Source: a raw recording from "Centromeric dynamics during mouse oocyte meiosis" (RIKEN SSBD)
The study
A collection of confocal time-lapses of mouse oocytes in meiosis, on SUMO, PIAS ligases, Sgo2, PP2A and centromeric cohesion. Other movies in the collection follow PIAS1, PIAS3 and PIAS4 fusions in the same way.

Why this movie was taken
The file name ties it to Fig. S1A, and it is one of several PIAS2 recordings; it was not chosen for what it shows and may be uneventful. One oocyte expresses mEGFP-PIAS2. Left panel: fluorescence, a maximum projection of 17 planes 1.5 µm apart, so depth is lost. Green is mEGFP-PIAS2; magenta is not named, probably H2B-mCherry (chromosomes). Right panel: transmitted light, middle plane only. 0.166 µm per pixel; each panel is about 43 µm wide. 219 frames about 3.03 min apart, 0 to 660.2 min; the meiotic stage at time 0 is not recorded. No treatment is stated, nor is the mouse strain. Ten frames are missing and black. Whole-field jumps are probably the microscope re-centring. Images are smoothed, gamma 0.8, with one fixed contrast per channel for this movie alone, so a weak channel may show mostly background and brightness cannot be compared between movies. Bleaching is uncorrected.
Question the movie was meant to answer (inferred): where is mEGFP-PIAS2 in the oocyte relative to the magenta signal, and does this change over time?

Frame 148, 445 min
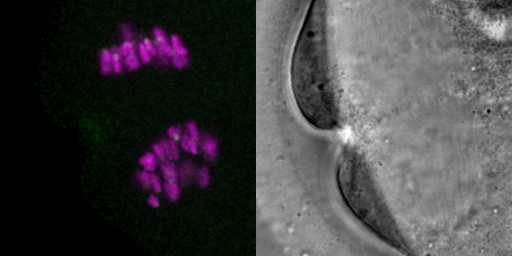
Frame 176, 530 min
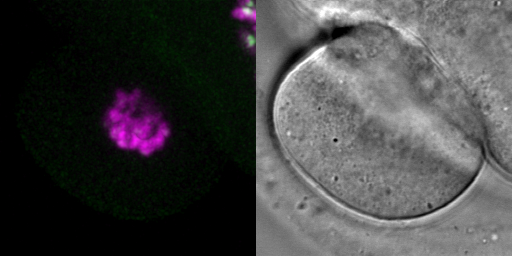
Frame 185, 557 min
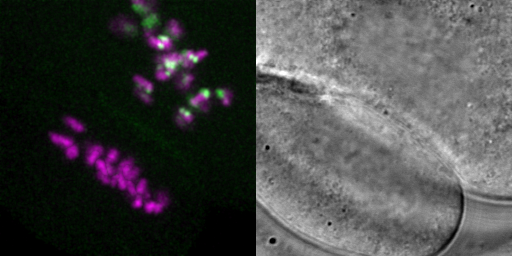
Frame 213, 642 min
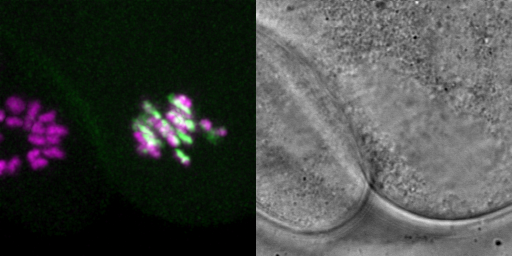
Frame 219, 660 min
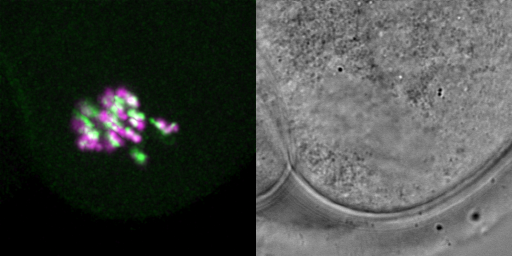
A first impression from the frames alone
Sister sets from one anaphase diverge: the oocyte's dyads gain strong mEGFP-PIAS2 and the polar body's lose it. Both sets carry weak foci at 445-469 min. By 545 min nearly every oocyte dyad has a bright focus, while the polar-body chromosomes, in the same field with a clear histone signal, show none through 642 min. Shared imaging makes bleaching or detection an unlikely cause. The polar body's diffuse PIAS2 is also lower, but loss of foci it already had needs more than a failure to add new protein. Possible causes are a binding threshold, different kinase, phosphatase or SUMO-protease activity, or loss of the pericentromeric platform in the polar body. The unusually large polar body makes this a useful within-experiment comparison.

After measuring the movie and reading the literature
Polar body chromosomes lose PIAS2 while egg's gain
In one mouse egg, both halves of the chromosomes carried similar spots of the SUMO enzyme PIAS2 just after the first meiotic division, but about an hour and a half later the egg's half carried several times more while the polar body's half had lost nearly all of it.

What was not tested comes first. The cause could not be examined: no SUMO, shugoshin, cohesin or kinase marker was imaged, and raw z-planes are not available. The same-construct replicates do not confirm the finding: PIAS2 L1 shows no foci, and PIAS2 L3 shows no divergence up to its end, about 80 min after anaphase.

In the main movie, the observation holds. In frames 153-156 both chromosome sets carry clear mEGFP-PIAS2 foci, and the integrated excess differs only about 1.3-fold. By frames 179-183 the oocyte set reads 158 over a cytoplasm of 9, the polar body set 11 over 5; by the end, 220 against 9. The polar body's magenta signal is unchanged over the loss.

The course is more complex than first described. Polar body foci dip, recover by about 520 min, and then fall within roughly 15 min as the compact plate spreads out. They are visible at 530 min, and faint spots persist later. Part of the peak fall comes from spreading in the projection, and most of the integrated loss overlaps a stage move. Neither accounts for a lasting fall of the integrated green with steady magenta, but a depth effect cannot be formally excluded.

The first reader's case against bleaching was wrong in its premise: only the polar body was imaged for about 55 min. Bleaching remains unlikely as the sole cause, because foci doubled during that imaging. The oocyte's rise began out of view.

Among other fusions, the end state appears in 1 of 1 PIAS1 and 1 of 1 PIAS3 movies, not in the one PIAS4 movie. PIAS3 L4 is the cleanest for imaging, since both sets stay in the field, but they are already unequal when first measured apart. Both polar bodies had clumped chromosomes, so ill health may contribute there.

The plainest account, inferred, is supply: the large oocyte makes or retains the fusion and the polar body does not. Polar body cytoplasm is dimmer in all three informative movies. For PIAS2 the cytoplasm falls by at most about 30% while foci fall about threefold, which suggests some change in binding or retention, though contamination by the oocyte border weakens that comparison.

The nearest paper opened, PMC12436617, cites Ding et al. 2018 for a PIAS/SUMO requirement in keeping pericentromeric cohesin after anaphase I. Ding et al., probably the source, could not be opened. What may be new is only the polar body contrast, and novelty is provisional.

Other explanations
1. Selective photobleaching: a real concern, since only the PB was imaged at frames 157-175. For: PB foci did dip early in that window (25 to 17, frames 157-163). Against: they then doubled (about 18 to 37, frames 163-173) under the same imaging, and PIAS3 L4 diverged with both sets always in the field. Cannot be excluded for PIAS1 L8, where PB green, cytoplasm and, for a time, magenta fell. About 4% as sole cause in PIAS2.
2. Depth, scattering or z-shift at re-centring: most of the integrated loss overlaps the stage move (176-178). Against: magenta mean x area is unchanged and the loss never reverses. z-planes are not available, so the first reader's refutation test could not be run. About 8%.
3. Projection: maximum projection of a compact plate exaggerates peaks and dispersal lowers them. It explains part of the p95 fall at 174-175, not the integrated fall from 18k to 6k to about 2k. About 5% as sole cause.
4. Loss of the pericentromeric platform, or altered kinase, phosphatase or SUMO-protease activity in the PB: fits loss near plate dispersal; no marker imaged. About 30% as main cause of the PIAS2 step.
5. Sick or dying PB: plausible for PIAS1 and PIAS3; less so for PIAS2, whose PB chromosomes disperse and re-gather. About 10%.
6. Overexpressed fusion differing from native protein: untested.

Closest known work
Nearest opened: PMC12436617 (passages on SUMO, Ding and polar body). Same: mouse oocyte, cites the SUMO pathway and PIAS as required for pericentromeric cohesin maintenance after anaphase I, targets unknown. Differs: the passages returned contain no PIAS comparison between PB and oocyte. Left as possibly new: only that PB-versus-oocyte contrast.
Ding et al. 2018 Curr Biol (no PMC id, not opened): probably the source; same proteins and stage; PB comparison not checked.
PMC9194678 (opened, passages): SUMO gathers around oocyte chromosomes during and after meiotic resumption; the PB appears only as a stage marker in passages returned.
PMC8013787 (opened, passages): cohesin deprotection in meiosis II; no SUMO or PB chromosome comparison in passages returned.
PMC4616058 (abstract only): SENP3 in mouse oocytes; no PB chromosome comparison in what was seen.

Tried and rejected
Bleaching as sole cause (unlikely: PB foci rise during PB-only imaging). PB out of volume (unlikely: magenta unchanged). Projection spreading as sole cause (integrated signal falls). Absence of any PB focus (too strong). Magenta bleed-through as source of foci (slope of green on magenta in metaphase 0.012, a check, too small). PIAS2 L1 as a replicate (no foci in either cell). Not possible here: raw z-planes, turnover, and staining for SUMO, Sgo2, REC8 or PP2A. Searches for PB/oocyte comparisons found none; the budget then ran out.

